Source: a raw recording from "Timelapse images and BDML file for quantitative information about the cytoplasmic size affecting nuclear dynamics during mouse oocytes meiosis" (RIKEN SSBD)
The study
The authors follow live mouse oocytes with normal, experimentally halved or doubled cytoplasm through meiosis I by 3D confocal time-lapse, to test how cytoplasm size affects the acentrosomal spindle and chromosome alignment. Companion recordings pair chromosomes with spindle, microtubule-organising centre (MTOC) or kinetochore labels.

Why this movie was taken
It is one of several recordings of chromosomes and MTOCs in oocytes listed as having doubled cytoplasm. Magenta: chromosomes (H2B-mCherry). Green: MTOCs (mNeonGreen-Cep192); label names are inferred from companion recordings. The spindle is unlabelled and may lie side-on, tilted or end-on. The single panel is a 53 µm field around the chromosomes, smaller than the cell, at 0.133 µm per pixel. Each of 87 frames is a maximum projection of 28 planes 1 µm apart, so depth is lost. Contrast is fixed per channel. The interval is not recorded (3 or 5 min in other recordings), nor is the time of nuclear envelope breakdown. Frames 44-68 are missing or incomplete and shown black. Stacks were apparently top-hat filtered and registered, so cytoplasm and overall drift are not shown. Sudden dimming may be loss of focus.

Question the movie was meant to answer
How do the MTOCs and chromosomes change in arrangement over time in an oocyte with doubled cytoplasm?

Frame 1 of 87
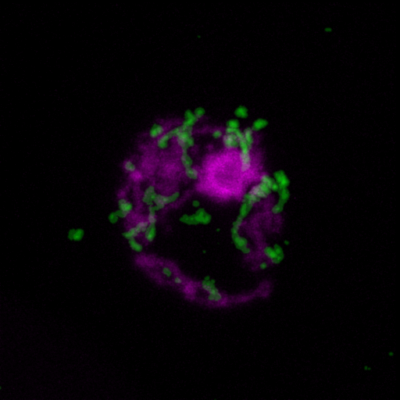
A mouse oocyte must build its first meiotic spindle without centrioles. Instead, many acentriolar MTOCs, marked here by Cep192, help nucleate microtubules. In other mouse oocytes, dynein stretches them into fragmenting ribbons along the nuclear envelope, KIF11 breaks them up further after envelope breakdown, and the pieces are then shared between two poles (PMC4501430). Chromosomes, marked by H2B, are meanwhile gathered and aligned as paired homologues. Doubling the cytoplasm changes the supply of spindle components and the volume around one chromosome set, so the test is whether poles and alignment still form properly.

The oocyte is probably still in late prophase I or just at envelope breakdown. Its chromatin still outlines a nucleus about 23 µm across, lying in broad, diffuse tracts rather than compact bivalents, with the densest chromatin in a ring that probably surrounds a nucleolus. The dark region nearby is chromatin-poor nucleoplasm or possibly a second nucleolar body.

The MTOCs have already spread into bent, branching ribbons several micrometres long over this outline, with only a few separate foci farther out. This fits dynein-driven stretching on the nuclear surface; ribbons that seem to cross the interior probably lie on its upper or lower face, flattened by projection. No bipolar arrangement exists yet.

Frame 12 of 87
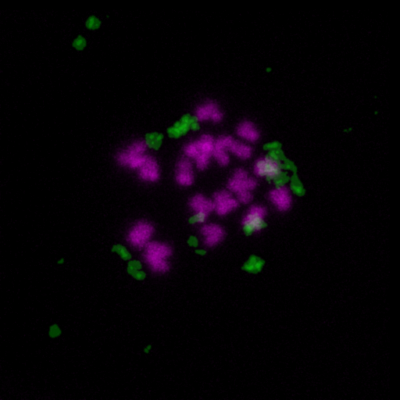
The oocyte has entered prometaphase I. Its chromatin has already collapsed inward at frame 2, and the nuclear outline and perinucleolar chromatin ring are gone by frame 3, so the envelope and nucleolus probably broke down just after frame 1, supporting the late-prophase reading. The chromatin first draws together into a tangled mass about 16–20 µm across, then condenses and resolves into separate, short bodies, probably bivalents, from about frame 8. These then spread over roughly 24 µm and are not aligned. In other mouse oocytes, an apolar microtubule mass individualises the chromosomes within an hour of breakdown (PMC4501430); that may be happening here, though microtubules are unlabelled.

The MTOCs lose their long ribbons over the nuclear face and collect mostly around the chromosome periphery as fewer, chunkier clusters. The largest forms a plate several micrometres long on one flank, with smaller groups elsewhere. This looks like regrouping, and two poles have not been sorted. However, Cep192 and H2B signals both weaken to a low around frames 7–9 and then recover, probably because the structure lies deeper, so fine MTOC fragments could have been missed. Several rounded foci lie well away from the chromosomes, probably as cytoplasmic MTOCs not yet gathered in.

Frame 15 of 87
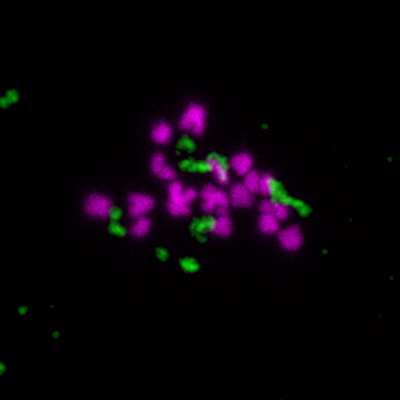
The oocyte is still in unaligned prometaphase I, and the chromosomes and their neighbouring MTOCs turn together. Chromosome pairs on one flank and the outlying MTOC opposite them shift in the same rotational sense, so forces probably act on a mechanically linked microtubule mass rather than on each chromosome separately. The distant foci instead share a different displacement, which may only be the registered chromosome set moving relative to the cytoplasm.

The bivalents become better separated, and their array goes from roughly round to about 29 by 20 µm. This could be early elongation or a wide array seen from a new angle, but it is not a metaphase plate.

The MTOCs remain in several clusters around and among the bivalents, without two dominant poles. The largest narrows from a perforated plate to a strand about 7 µm long, through compaction or by turning edge-on. Two distant foci come into apparent contact and stay together, suggesting cytoplasmic MTOC clustering, although projection could mimic it.

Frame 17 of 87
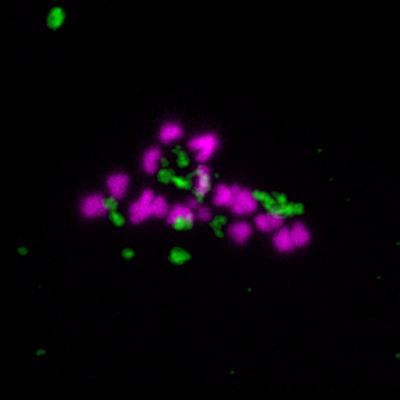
The oocyte remains in early prometaphase I, and its MTOCs are being drawn out and divided rather than gathered into two poles. The cluster along the lower edge of the array first trails a tail, then appears as two pieces about 5 µm apart, one still overlapping a bivalent. Local microtubule forces, perhaps from KIF11, probably pull such clusters apart, although depth could hide a connecting thread. The large flank MTOC opens from a strand into a branched, perforated plate again, so its earlier narrowing was probably a turn or reversible stretching, not lasting compaction.

The bivalents stay unaligned. Those at the upper end move inward and surround several MTOC pieces, while the array flattens to about 31 by 15–16 µm. Collective turning, which continues in this interval, or inward forces could explain this.

Two MTOCs just outside the array move apart rather than merging. A large MTOC about 3 µm long enters far from the chromosomes, so substantial MTOC material still lies outside the forming spindle.

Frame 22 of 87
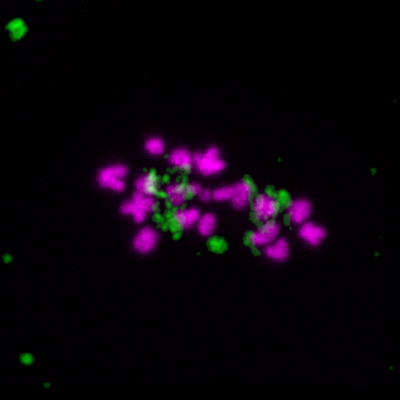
The oocyte is still in prometaphase I, but its MTOCs have begun to sort into two groups. The clusters on one side join into a network, while the branched plate on the other side opens into an arc around several bivalents. Their centres are about 12–13 µm apart. The two pieces that split off the lower-edge cluster go to opposite groups and are now about 11 µm apart, supporting the idea that active sorting drew them apart, perhaps by KIF11 sliding antiparallel microtubules. The MTOCs also become more beaded, so fragmentation accompanies this regrouping.

These are not yet mature spindle poles. Bivalents surround both groups and extend beyond them, with only a few bridging the gap, so there is no metaphase plate. The chromosome array does not lengthen steadily: it draws in from about 31 to 27 µm by frames 18–20, then opens back to 31 µm by frame 22. Outward forces therefore oppose the early gathering, or the array tips in depth and returns, and MTOC sorting proceeds without net elongation.

One small outlying focus approaches and joins the nearer group by frame 21, consistent with microtubule capture. A larger one comes closer but remains separate.

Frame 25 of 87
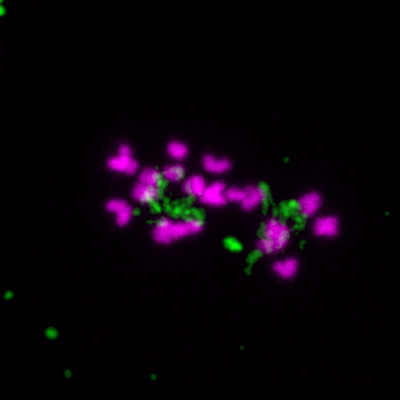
The oocyte is still in prometaphase I. Its two MTOC groups persist as separate bodies rather than rejoining, which strengthens the case for sorting. Their centres remain about 13–14 µm apart and the chromosome array about 30 µm long, so the spindle is not clearly elongating.

The change is within each group. The network on one side draws in from an open mesh to a denser, bent cluster, and the bivalents that overlapped it now lie mostly around its edge, three packed into a bar along one side. Microtubule crosslinking and minus-end motors probably cluster the MTOCs while outward forces push chromosomes to the surface, though tilting could contribute. The opposite group does not compact: its arc splits into a strand, a beaded cluster and a tail that trails off the array.

One chain of bivalents bridges the groups, so there is no plate. The large nearby MTOC becomes oblong but stays unincorporated.

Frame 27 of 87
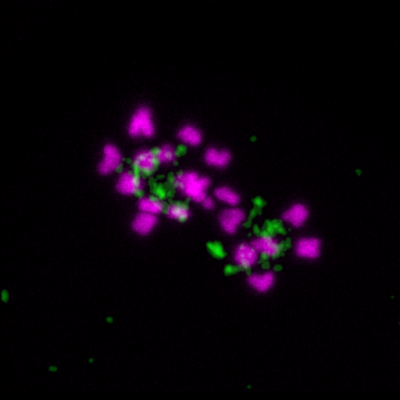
The oocyte is still in prometaphase I, and its two MTOC groups are turning and moving slightly apart as parts of one linked structure. The axis joining them swings about 15–20°, and their centres go from roughly 14 to 16 µm apart while the chromosome array stays about 30 µm long. Motor sliding could push them apart, but a tilting axis could also account for this small gain.

The large unincorporated MTOC turns with the array, whereas the small distant foci share a different drift. It is therefore probably already tethered by microtubules, though not yet merged.

The denser MTOC group seen at frame 25 opens into a beaded mesh again, so that compaction was reversible or partly a matter of viewing angle. Its bar of three bivalents breaks up, and bivalents now ring the group. In the other group, the trailing tail appears separate, then shortens into a rounded piece touching a bivalent. A bivalent chain still bridges the groups, without a plate.

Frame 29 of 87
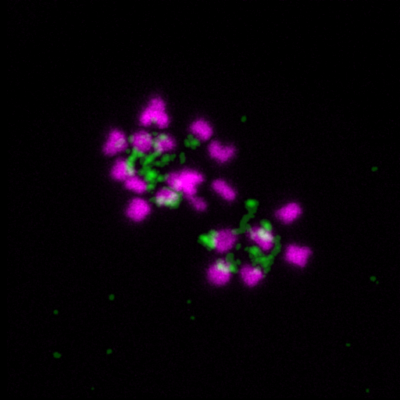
The oocyte is still in prometaphase I, and its bivalents are separating into two clusters around the two MTOC groups instead of gathering on an equator between them. The lower bivalent in the bridging chain moves toward the smaller MTOC group, leaving a projected gap of several micrometres. Roughly 13–14 bivalents stay with one group and six with the other. This is not anaphase: whole bivalents appear to be moving, probably under uneven pulling or transport along each MTOC group's microtubules, although tilting may exaggerate the gap.

The MTOC centres go from about 16 to 18 µm apart and their axis turns about 8–10° further, while the array stays near 31 µm long. This continues the earlier trend, but tilt could still add to it.

In the smaller group, one bivalent shifts outward by about 4 µm, leaving several bivalents around a more open MTOC arc. The trailing tail now overlaps that bivalent. The large unincorporated MTOC comes to lie against the former bridging bivalent, consistent with its being tethered, though depth could mimic contact. In the larger group, one MTOC piece loosens into beads, so fragmentation continues.

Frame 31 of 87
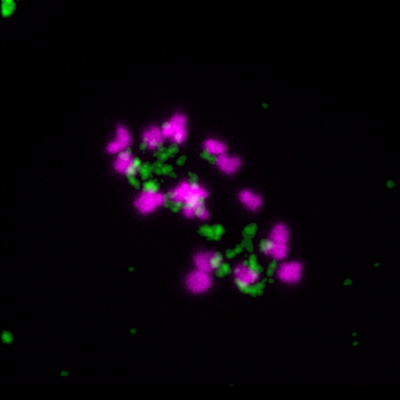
The oocyte is still in prometaphase I, and its bivalents are moving to the rims of the two MTOC groups. In the larger group, two bivalents that overlapped the MTOC network shift outward beside another, leaving a beaded mesh nearly ringed by chromosomes. In the smaller group, one leaves the MTOC arc and stacks against an outer neighbour. Plus-end-directed motors on chromosomes and growing microtubules probably push them outward, though turning of the structure may contribute.

The axis joining the MTOC centres turns about 10° further, but their separation stays near 18 µm and the array near 31 µm, so pole separation has paused. One bivalent now sits about midway between the groups, but no plate exists.

The large unincorporated MTOC separates from the former bridging bivalent and enters the gap between the groups, so their contact was transient or projected. Two sizeable MTOCs appear far from the chromosomes, showing that recruitment is incomplete.

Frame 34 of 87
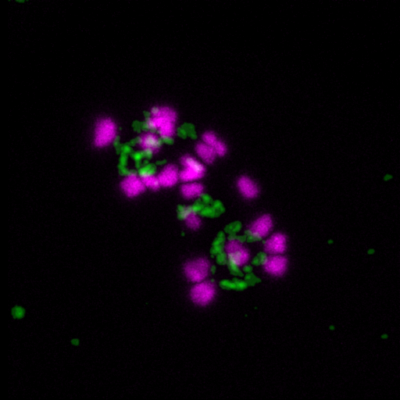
The oocyte is still in prometaphase I, and part of its MTOC material now forms a third cluster between the two main groups. MTOC pieces slip out from beneath the packed bivalents of the larger group as the formerly unincorporated MTOC closes on them. By frame 34 they form one perforated body, apparently joined to a piece overlapping a nearby bivalent. Microtubule capture and minus-end motors could drive this, although projection could mimic fusion. Two-way sorting is therefore less complete than the earlier notes implied.

The packed bivalents spread into a bent row on the inner side of the larger group, probably as microtubules from both sides act on them. This is not a metaphase plate: others remain dispersed around both groups. In the smaller group, MTOCs open into an incomplete ring, with one bivalent in projection inside it and five around the outside.

The main groups remain about 18–19 µm apart with little further turning, so local regrouping, rather than clear spindle elongation, dominates. The distant foci remain outside.

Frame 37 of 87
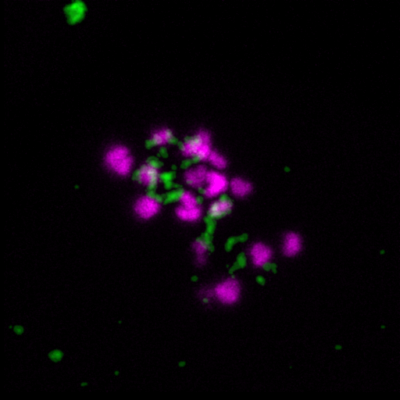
The oocyte is still in prometaphase I, with its third MTOC cluster drawn out between chromosomes. Through frame 36 this perforated plate narrows into a bent strand, reaching about 7–8 µm by frame 37, its ends overlapping a bivalent beside the larger group and the one in the gap. Microtubule forces from both sides probably stretch it, although turning edge-on could contribute.

The larger group's inner bivalent row loosens, leaving bivalents around a beaded mesh and no plate. Up to frame 36, the smaller group's incomplete MTOC ring fills into a denser network.

That group's abrupt loss of bivalents and MTOC pieces at frame 37 is probably not disassembly: neighbouring bivalents fade, while a distant MTOC about 3 µm across and new foci appear, as expected if the imaged depth shifted and cut off part of the structure. The two groups therefore probably lie at different depths, making the earlier 18–19 µm separation a minimum. The large MTOC confirms substantial unincorporated material, but not fresh assembly.

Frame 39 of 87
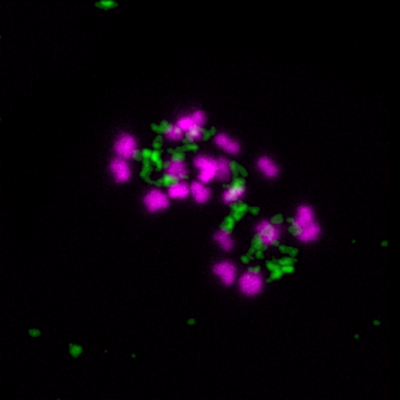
The oocyte is still in prometaphase I, and both MTOC groups persist, linked by a third body. The smaller group's MTOC network and six or so bivalents are back by frame 38, too quickly for reassembly, which supports the earlier view that frame 37 missed part of its depth. Group centres remain about 19 µm apart and the array about 31 µm long.

The bridging MTOC strand sends an arm toward the smaller group at frame 38. By frame 39 the arm is a short stub and the strand a thicker, two-lobed body, with another piece overlapping the adjacent bivalent. Microtubules from both sides probably compete for it, though turning could mimic shortening.

In the larger group, the brightest MTOC material and a neighbouring bivalent appear to swap sides, suggesting that layers at different depths are turning or sliding past each other. One bivalent on its outer side moves about 2 µm farther out, and others line the rim, so outward forces still outweigh alignment and no plate forms.

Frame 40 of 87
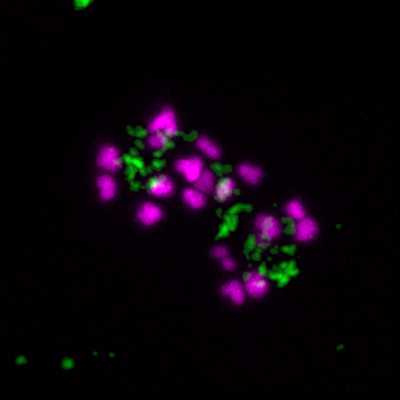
The oocyte is still in prometaphase I, and its chromosome array turns as one linked structure while its MTOC groups move slightly apart. Bivalents at the outer edge of the larger group and those below the smaller group shift in the same rotational sense, by roughly 5–10°. The MTOC centres go from about 19–20 to 22 µm apart, resuming a separation that had paused. Motor-driven sliding of antiparallel microtubules could contribute, but one interval of tilt could produce the same gain.

The bridging MTOC remains between the groups as a bent strand about 6 µm long, but pulls clear of the bivalents at both ends. The lower one moves about 2 µm toward the smaller group and now shows two lobes. These are probably its homologues, stretched by opposing forces or seen from a new angle; this is not evidence of anaphase.

In the larger group, the MTOC mesh becomes more beaded and two inner bivalents apparently overlap, perhaps only in projection. Bivalents still surround both groups, so alignment has not followed pole separation.

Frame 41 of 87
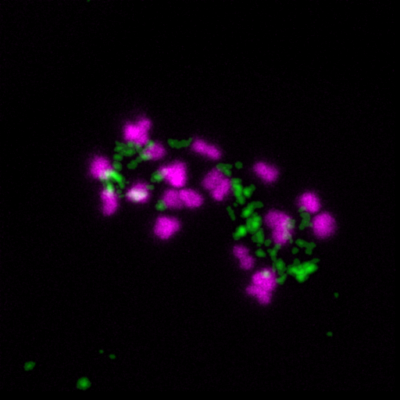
The oocyte is still in prometaphase I, but its two halves now pull apart more clearly. Bivalents around the smaller MTOC group shift outward by about 2–3 µm, while several in the larger group move the opposite way, and the array lengthens from about 31 to 34 µm. The MTOC centres go from about 22 to 24–25 µm apart. Sliding of antiparallel microtubules, perhaps by KIF11, could elongate the structure, although both halves also turn in the same sense, so tilt may add to the gain.

The bridging MTOC breaks into beads, and pieces slip out from beneath a bivalent beside it. Together they form an interrupted chain about 15 µm long, apparently continuous with the smaller group, so the third body may be joining that group. In the larger group, the brightest MTOC strand lies closer to the outer bivalents, as expected for poleward sorting. No plate forms; mostly MTOCs, not bivalents, fill the middle.

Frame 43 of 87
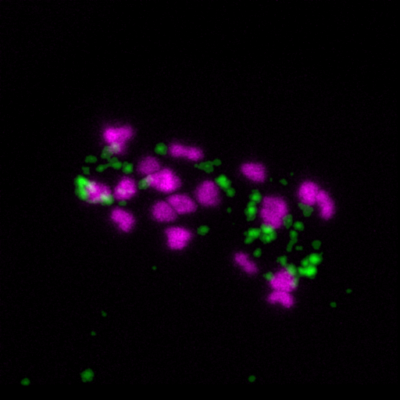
The oocyte is still in prometaphase I, and the brightest MTOCs of its two groups are becoming more pole-like. In the larger group, the bright strand passes from the inner to the outer side of an end bivalent and compacts there. The brightest MTOC clusters are now about 32 µm apart, up from 28 µm, while the array stays about 33–34 µm long. MTOCs are therefore moving through the chromosome set, probably by microtubule sliding and minus-end clustering, although both halves also turn together by about 7°, so tilt may contribute.

The beaded chain in the middle breaks into rounded clumps. One stays beside the larger group's inner bivalent, others gather by the smaller group, and a gap of about 3 µm opens between them. The third body is thus dividing between the groups, not simply joining the smaller one as I suggested. Sorting remains imperfect: one small MTOC apparently crosses inward past the larger group's bivalents. Bivalents still surround both groups, without a plate.

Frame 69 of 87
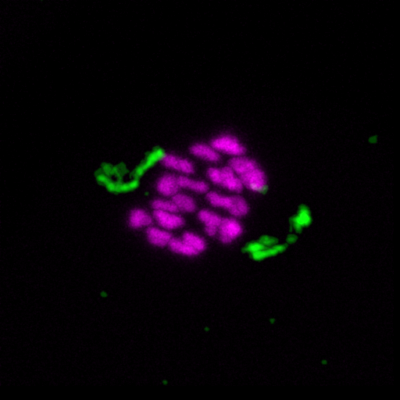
The oocyte has built a bipolar spindle during the missing frames, and its bivalents have gathered between the poles, so it is now in late prometaphase I or approaching metaphase. MTOCs no longer run through the chromosome set: nearly all lie in two opposed bodies about 22 µm apart. The chromosome array has shrunk from about 33 µm long to roughly 15 by 17 µm. Many bivalents lie lengthwise along the pole axis, as expected if opposing kinetochore pulls have bioriented them. They still appear intact, so this is not anaphase.

Neither process is finished. The bivalents form a broad belt rather than a thin plate, though a tilted plate could look similar. Each pole is a wide, bent ribbon about 10 µm across, one of them as two clumps joined by a thin bridge, and one small MTOC still overlaps an edge bivalent.

Minus-end clustering and microtubule sliding probably completed sorting, but the gap hides the order of events and whether today's poles descend from the two earlier groups.

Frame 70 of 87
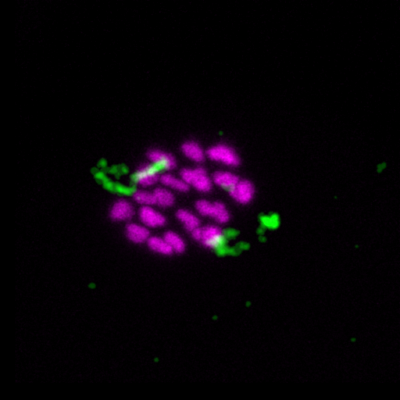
The oocyte keeps its bipolar organisation, and its spindle is probably tilting rather than collapsing. The pole centres close from about 22 to 17 µm apart in projection, while the chromosome belt does not shrink along that direction (about 15–16 µm) and many bivalents keep their lengthwise orientation. Both poles now overlap edge bivalents, as expected if one end of the spindle rises and the other sinks. Bivalents around the belt and the pole axis also turn in the same rotational sense, by roughly 5–10°, showing that they move as part of one linked structure. Real spindle shortening could contribute, since depth is lost.

One pole comes apart: its thin bridge breaks, leaving a compact clump and an open, hooked group at the belt's edge, so MTOC clustering there is still loose and reversible. The small MTOC at an edge bivalent shifts inward by about 2–3 µm relative to the belt, in the same direction as this pole. That fits shared tilting better than independent transport. There is still no thin plate or anaphase.

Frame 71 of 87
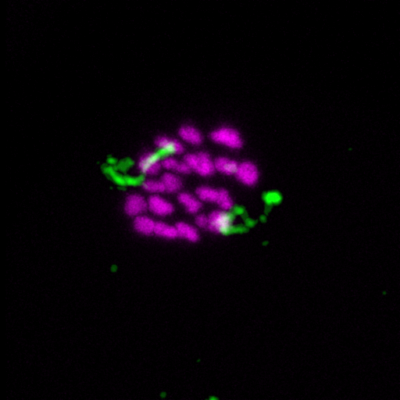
The oocyte keeps its bipolar spindle, and the pole that came apart at frame 70 is starting to reconnect. Its compact clump rounds up and trails a beaded tail toward the open, hooked group, whose two arms draw together into a nearly closed ring, leaving only a gap of about 1 µm or less between the beads. Dynein-like minus-end motors and microtubule crosslinkers probably pull such fragments back together, although a small tilt could also bring the pieces into line. Either way, this supports the view that the pole is loosely held and can change reversibly.

The bivalents and both poles turn together by roughly 5–6°, so the spindle moves as one linked body. The small MTOC stays with its edge bivalent through this turn. The pole separation and the length of the chromosome belt each fall by only about 1 µm, so neither continued tilting nor real shortening is clear. The bivalents remain in several rows, without a thin metaphase plate or homologue separation.

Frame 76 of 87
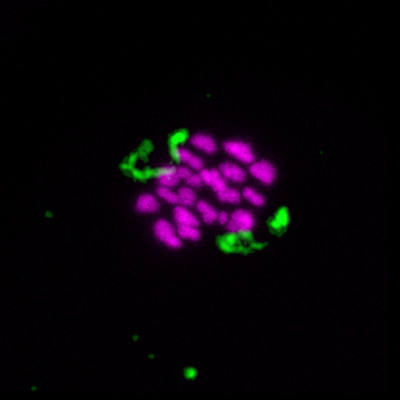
The bipolar spindle is pivoting, and its poles are still not single, compact bodies. The pole axis turns by about 15°, and the bivalents turn with it, keeping their lengthwise orientation as expected of biorientation. The poles move clear of the chromosomes to about 20 µm apart by frame 72, then return to about 17 µm from frame 74. This to-and-fro favours wobbling tilt over steady shortening, though spindle length could also fluctuate.

The reconnection I suggested at frame 71 does not hold. That pole's clump draws in its beaded tail, while the open ring thickens into a perforated plate, leaving a gap of about 2 µm. At the other pole, a strand shortens into a hook. MTOC material is therefore clustering within fragments without uniting them.

The small MTOC overlapping an edge bivalent probably leaves the belt at frame 72 and is no longer separate by frame 74, perhaps merged into the nearby pole. A focus about 2 µm wide remains far outside. The bivalents stay intact, in several rows rather than a thin plate.

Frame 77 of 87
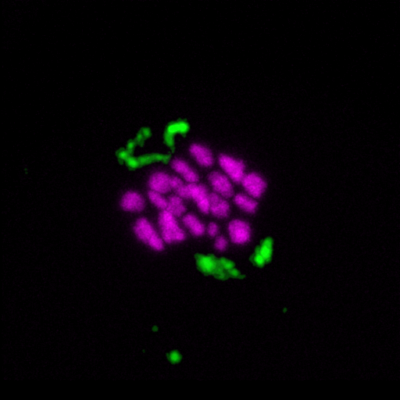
The bipolar spindle swings again and probably levels out in part. The pole axis turns by about 15–17° and the poles separate from about 17 to 19 µm, with MTOCs at both ends moving clear of the bivalents they overlapped. The bivalents turn the same way, by roughly 10°, and their belt does not thin. Rotation in three dimensions fits this better than alignment, supporting the wobble inferred at frame 76, although a levelling plate should also look thinner, so some real movement of the poles is possible.

Near one pole, a small chromatin body emerges from beside a larger bivalent and now lies about 2 µm from another small body, nearly along the pole axis. They may be homologues of one small bivalent under tension, though early separation or two overlapping bivalents revealed by the turn are also possible. The other bivalents look intact, so this is not anaphase.

That pole's perforated plate fills in, but stays apart from its neighbouring clump. At the opposite pole, the tips of two MTOC strands nearly touch, perhaps only in projection. The largest distant MTOC is now about 15 µm from the nearer pole's centre rather than 20 µm, partly because that pole swung toward it; it remains unincorporated.

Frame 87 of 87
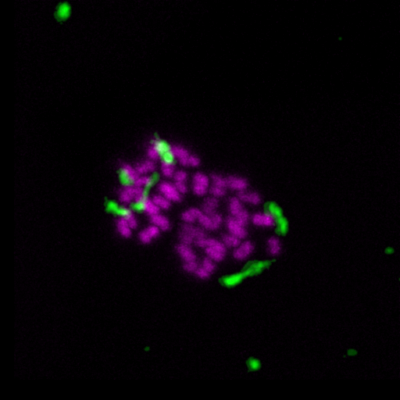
The oocyte has entered anaphase I: from frame 86 its bivalents split into more numerous, smaller bodies, and by frame 87 these move apart as two sets. In other oocytes, APC/C activity frees separase to cleave arm cohesin, releasing homologues while sister centromeres stay joined. Here the set centres lie about 10 µm apart, with a narrow gap partly open between them.

Until frame 85 the bivalents remain in several rows while the spindle swings one way to about frame 81, then back by about 60°. Their belt narrows to about 12 µm along the pole axis without becoming a thin plate in projection. The poles lie only 15–17 µm apart from frame 82 to 86, closer than in companion oocytes viewed side-on (about 24–33 µm), so tilt probably hides a plate. They then reach 18 µm at frame 87, as one set comes to overlap its MTOCs. Poleward movement therefore probably dominates, though pole separation or tilt may add.

Neither pole unites: one keeps two bodies, while the other's hook and strand meet by frame 80, then separate into several pieces. A distant MTOC comes within about 3 µm of one pole body in projection at frame 81, then lies about 15 µm from the pole by frame 87; this passing contact produced no capture. Overlap prevents counting, so equal segregation remains untested. The two small bodies noted at frame 77 stay close through frame 85, arguing against progressive early separation; a small body, perhaps one of them, leads toward its pole at frame 86.

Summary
The oocyte builds its spindle without centrioles: MTOCs nucleate microtubules, and motors probably sort them into two poles while kinetochores attach. The interval is unrecorded, so times are frames; at 3–5 min each, the movie would span roughly 4–7 h, and the longer value sits closer to the 8 h or more reported for mouse meiosis I (PMC5797964). At frame 1, MTOC ribbons lie over a nucleus, whose outline is gone by frame 3. Bivalents condense from about frame 8 and spread, unaligned, while MTOCs regroup into chunky clusters. By frame 22 these form two groups about 12–13 µm apart, and by frames 41–43 MTOCs become more pole-like, after a third cluster appears between the groups (frame 34) and divides. Bivalents meanwhile surround the groups. After the gap (frames 44–68), a bipolar spindle holds a broad belt of bivalents, many lying along its axis. It swings and probably tilts through frames 70–85, with poles still in pieces. From frame 86, homologues separate in anaphase I, and two sets are visible at frame 87.

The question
The movie answers the question partly. MTOCs go from nuclear ribbons (frame 1) to scattered clusters (12–17), two loosely sorted groups with material between them (22–43), then opposed but fragmented poles (69–87). Chromosomes go from diffuse chromatin to dispersed bivalents (12), rings around MTOC groups (29–31), a broad belt (69) and two separating sets (87). MTOC sorting therefore begins well before chromosomes gather between poles. The key transition, from an unaligned array about 34 µm long to a belt about 15 by 18 µm, falls in the missing frames. Projection blurs distances. A companion electrofusion control also passes through an array about 30 µm long, so a long, unaligned array is not by itself a sign of doubled cytoplasm; one sparsely sampled control cannot settle what is.

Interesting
1. One large MTOC stays outside the spindle through anaphase. It can be followed from frame 75 to 87 and comes within about 3 µm of a pole in projection at frame 81 without joining it. Spindle capture may have limited reach, the two may have been at different depths, or other forces may hold it away. I am confident that it stayed unincorporated, less that it truly came close. Whole-cell 3D tracking with labelled microtubules, in oocytes of different sizes, would test capture range.

2. Bivalents ring each MTOC group before gathering between poles (frames 25–43). In other mouse oocytes, chromosomes travel over the surface of a single apolar spindle to form a belt at its future equator (PMC12457643); here they seem to surround two linked MTOC groups. Microtubules and chromokinesins may push chromosomes outward before stable kinetochore attachment. The pattern is fairly secure, the mechanism a guess. Kinetochore imaging, cold-stable microtubule assays and chromokinesin depletion could test it.

3. Anaphase begins with poles in several pieces (frames 69–87), so compact poles may not be needed for homologue separation. Two other doubled oocytes in the dataset also have poles in pieces late in the movie. I am confident about the fragments. The lack of a thin plate is much less certain: the poles are only about 15–22 µm apart here, against 24–33 µm in companion oocytes viewed side-on, and the control's chromosomes change from a narrow band to several rows as its spindle tilts. Uncollapsed stacks would show whether a plate formed, and pole measurements across oocyte sizes would test whether large cytoplasm loosens poles.

